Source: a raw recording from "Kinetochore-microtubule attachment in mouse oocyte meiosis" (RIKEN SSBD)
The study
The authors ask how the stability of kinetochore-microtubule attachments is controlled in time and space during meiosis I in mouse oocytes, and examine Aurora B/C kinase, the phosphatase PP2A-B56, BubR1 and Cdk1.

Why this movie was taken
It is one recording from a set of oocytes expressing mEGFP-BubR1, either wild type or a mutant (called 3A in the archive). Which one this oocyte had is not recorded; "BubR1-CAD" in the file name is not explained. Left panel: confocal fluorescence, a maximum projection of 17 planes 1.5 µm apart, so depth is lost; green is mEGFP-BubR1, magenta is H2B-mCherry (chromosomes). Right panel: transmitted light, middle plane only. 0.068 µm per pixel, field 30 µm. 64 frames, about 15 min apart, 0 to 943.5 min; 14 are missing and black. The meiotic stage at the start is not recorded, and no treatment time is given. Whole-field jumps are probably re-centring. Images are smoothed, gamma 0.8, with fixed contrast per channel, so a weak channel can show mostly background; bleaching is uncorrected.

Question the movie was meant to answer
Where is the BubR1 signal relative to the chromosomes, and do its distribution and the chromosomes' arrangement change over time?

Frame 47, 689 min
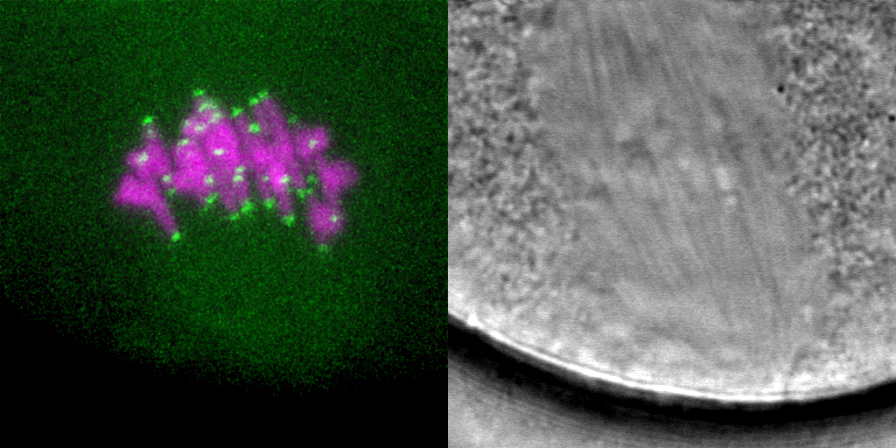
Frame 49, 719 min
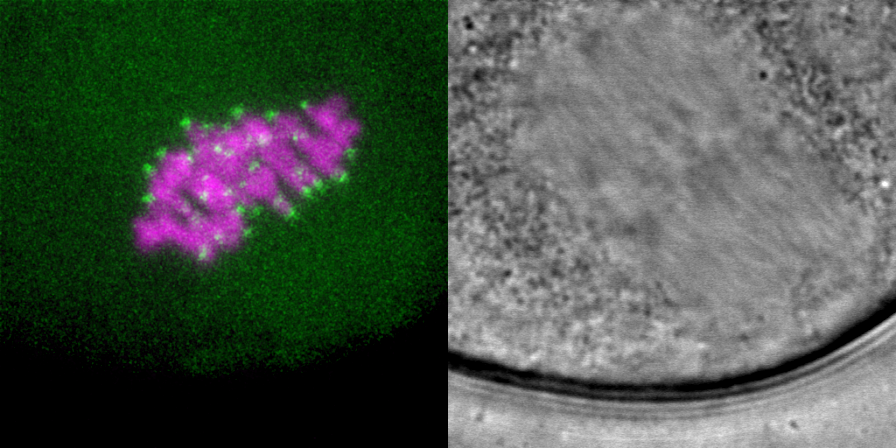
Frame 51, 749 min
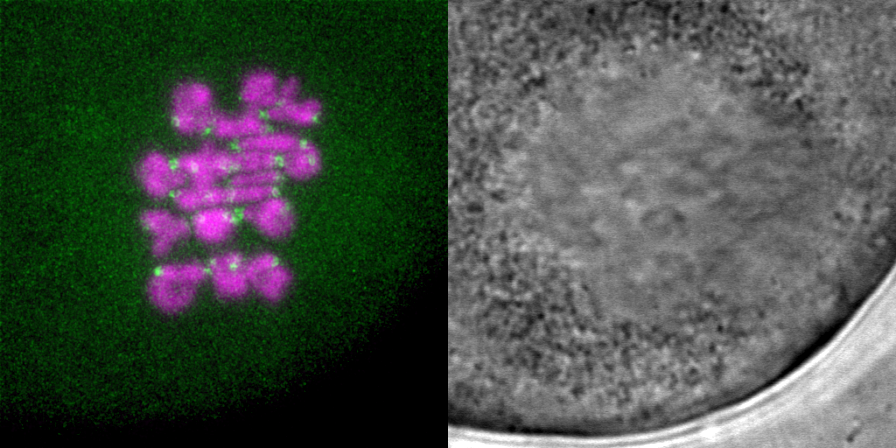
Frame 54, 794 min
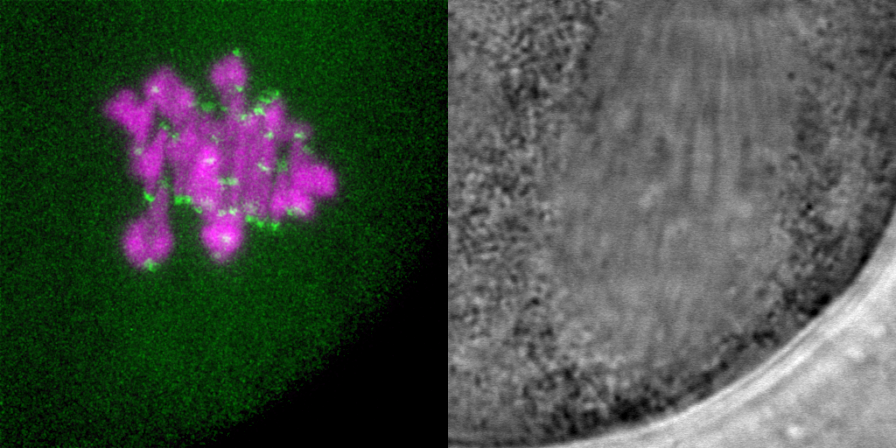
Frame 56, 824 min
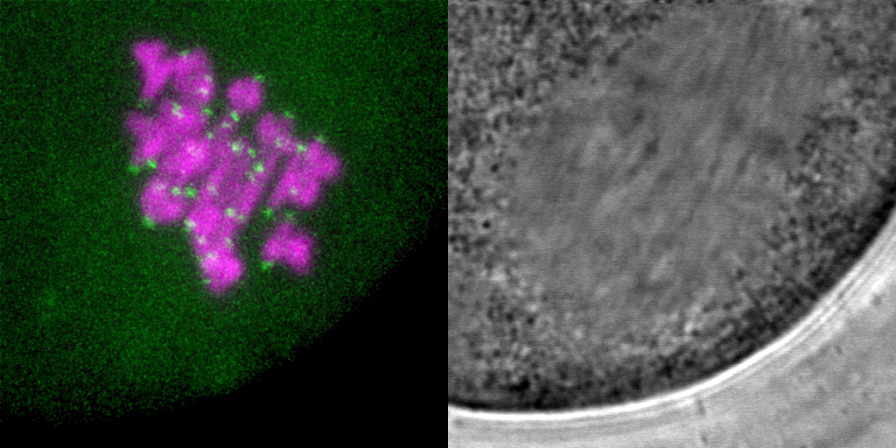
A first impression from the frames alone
Congression is nearly complete, then reverses, and bivalents leave the array late. Seen: the last isolated bivalent joins by 674 min and the plate looks even at 719 min. From 749 to 944 min rounded bodies again lie outside it, and one stays detached to the end. Viewing angle explains part of the loosening at 749 min, but bodies lying poleward when the fibres are in plane (794 and 944 min) do not fit that alone. Established: a normal mouse oocyte holds its plate and enters anaphase. Inference: attachments may remain correctable or become destabilized, cohesion may weaken, or the expressed BubR1 may alter the balance between kinase and phosphatase. The construct is unknown.

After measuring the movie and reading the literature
Aligned chromosome pairs look looser late: tilt or loss?
In one of four mouse oocytes, which never divided during the recording, the row of paired chromosomes was tight at about 11 to 12 hours and broader in all ten later frames, but the division spindle turned at that moment and the flattened images cannot show whether chromosomes really left the row or were only seen at an angle.

The deciding test cannot be run here: measuring each bivalent's distance from the equator in 3D needs the z-stacks, and only a maximum projection exists. Substitute tests of the tilt explanation did not support it. What follows is one oocyte of four.

This oocyte builds a bipolar spindle, aligns its bivalents slowly and does not enter anaphase by 944 min. The projected array is narrowest at 675, 690 and 720 min (axis-free SD 1.88-2.03 um) and broader in all 10 readable later frames (2.69-3.31 um); 8 of 10 also exceed every value at 540-660 min. This does not depend on the fibre direction: for any axis within 20 degrees, 4-15% of chromatin lies beyond 5 um late, against 0.1% or less at 675-720 min. So the change in the picture is real. Alignment was not quite complete at 674 min, since a body about 5 um poleward persisted to 690 min. No single bivalent was followed out of the plate.

Projection could have produced it. The spindle turns between 690 and 780 min, just as the array broadens, and an aligned plate tilted by 45 degrees would have a median thin SD of 2.99-3.23 um in four toy models. But the tilt was not shown to be that large. Array thickness does not follow the elongation of the spindle section (21 frames, Spearman -0.08, p 0.74), compact frames at 675 and 690 min have low elongation, and paired kinetochores are not clearly closer late. These measures are imperfect: section outlines touch the image edge and the pairing is impure. At 945 min fibres are clear and the section is the most elongated of all (1.95), yet SD is 3.09 um; a 15-degree tilt cannot give this and 30 degrees only just can. At 900 min, however, the SD (2.69) lies within the 540-660 min range, which speaks against steady loss.

The other three oocytes divide much earlier, so they neither repeat nor refute it.

I hold tilt at about 50% and real partial loss of alignment at about 40%; the rest is hidden overlap. If real, it would be an oocyte meiosis I case of the scattering seen in human cells held in metaphase (PMC3149067). Mechanism is untested: construct unknown, no attachment or cohesion readout. The source paper's abstract does not mention it; its full text and Figure 6 could not be checked. Fitting a plane to the 3D positions at 690-720 and 900-945 min, as in PMC12457643, would settle it.

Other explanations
1. Real partial loss of alignment, cause untested (about 40%). For: 10 of 10 later frames broader than 3 of 3 compact ones; 945 min; no shortening of bivalents. Against: starts exactly with the rotation; 900 min (2.69 um) is within the 540-660 min range (2.34-2.86), so it would have to recover and loosen again; no bivalent tracked; 0 of 3 other oocytes.
 1a. Attachments destabilized by Aurora B/C or too little PP2A-B56: untested, construct unknown.
 1b. Cohesion weakening in a long arrest: untested; no separated chromatids identified, but projection could hide them.
 1c. Greater stretching of bivalents: not supported by the bar lengths, which are too impure to exclude it.
2. Outliers never aligned and hidden by overlap at 675-720 min (about 10%, partly overlapping with tilt). For: one body at +5 um at 675-690 min.
3. Threshold, bleaching or display: unlikely; separate bodies are visible in unprocessed frames.
4. Start of anaphase: not supported; no separation into two masses by 945 min.

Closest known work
Nearest: PMC3149067 (passages opened). Human mitotic cells held in metaphase scatter chromosomes from a formed plate through uneven cohesion loss, with spindle rotation. Same: long arrest, bodies off a formed plate, rotation. Different: mitosis, single chromatids shown. What would be left as new: the same kind of event in oocyte meiosis I, if the z-stacks confirm it.
PMC6599003 (passages opened): PLK1 inhibition lets plates form and then collapse; APC/C-inhibited controls stayed aligned. Different: drug, somatic cells.
PMC7072534 and PMC7363986, passages opened: summarize the source paper's Aurora B/C versus BubR1-PP2A-B56 account. Same system; no late departure from the plate in the passages read.
PMC12457643 (passages opened): same laboratory, misalignment from 3D chromosome positions by principal component analysis, the test needed here. Different: Kif11 dose.

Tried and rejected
Withdrawn from my first version: novelty "artefact"; "most of the loosening is tilt"; "one compact frame"; tilt near 30 degrees from bars read by eye (the automatic measure does not show shortening). Structure-tensor axis was biased by the cell edge; the autocorrelation axis failed in several frames; kinetochore detection over-counted; component counts of detached bodies depended on threshold; section outlines touch the edge. Fibre coherence is high at 780-945 min but may depend on contrast direction. Searches for oocyte alignment reversal gave no closer case by title and abstract.

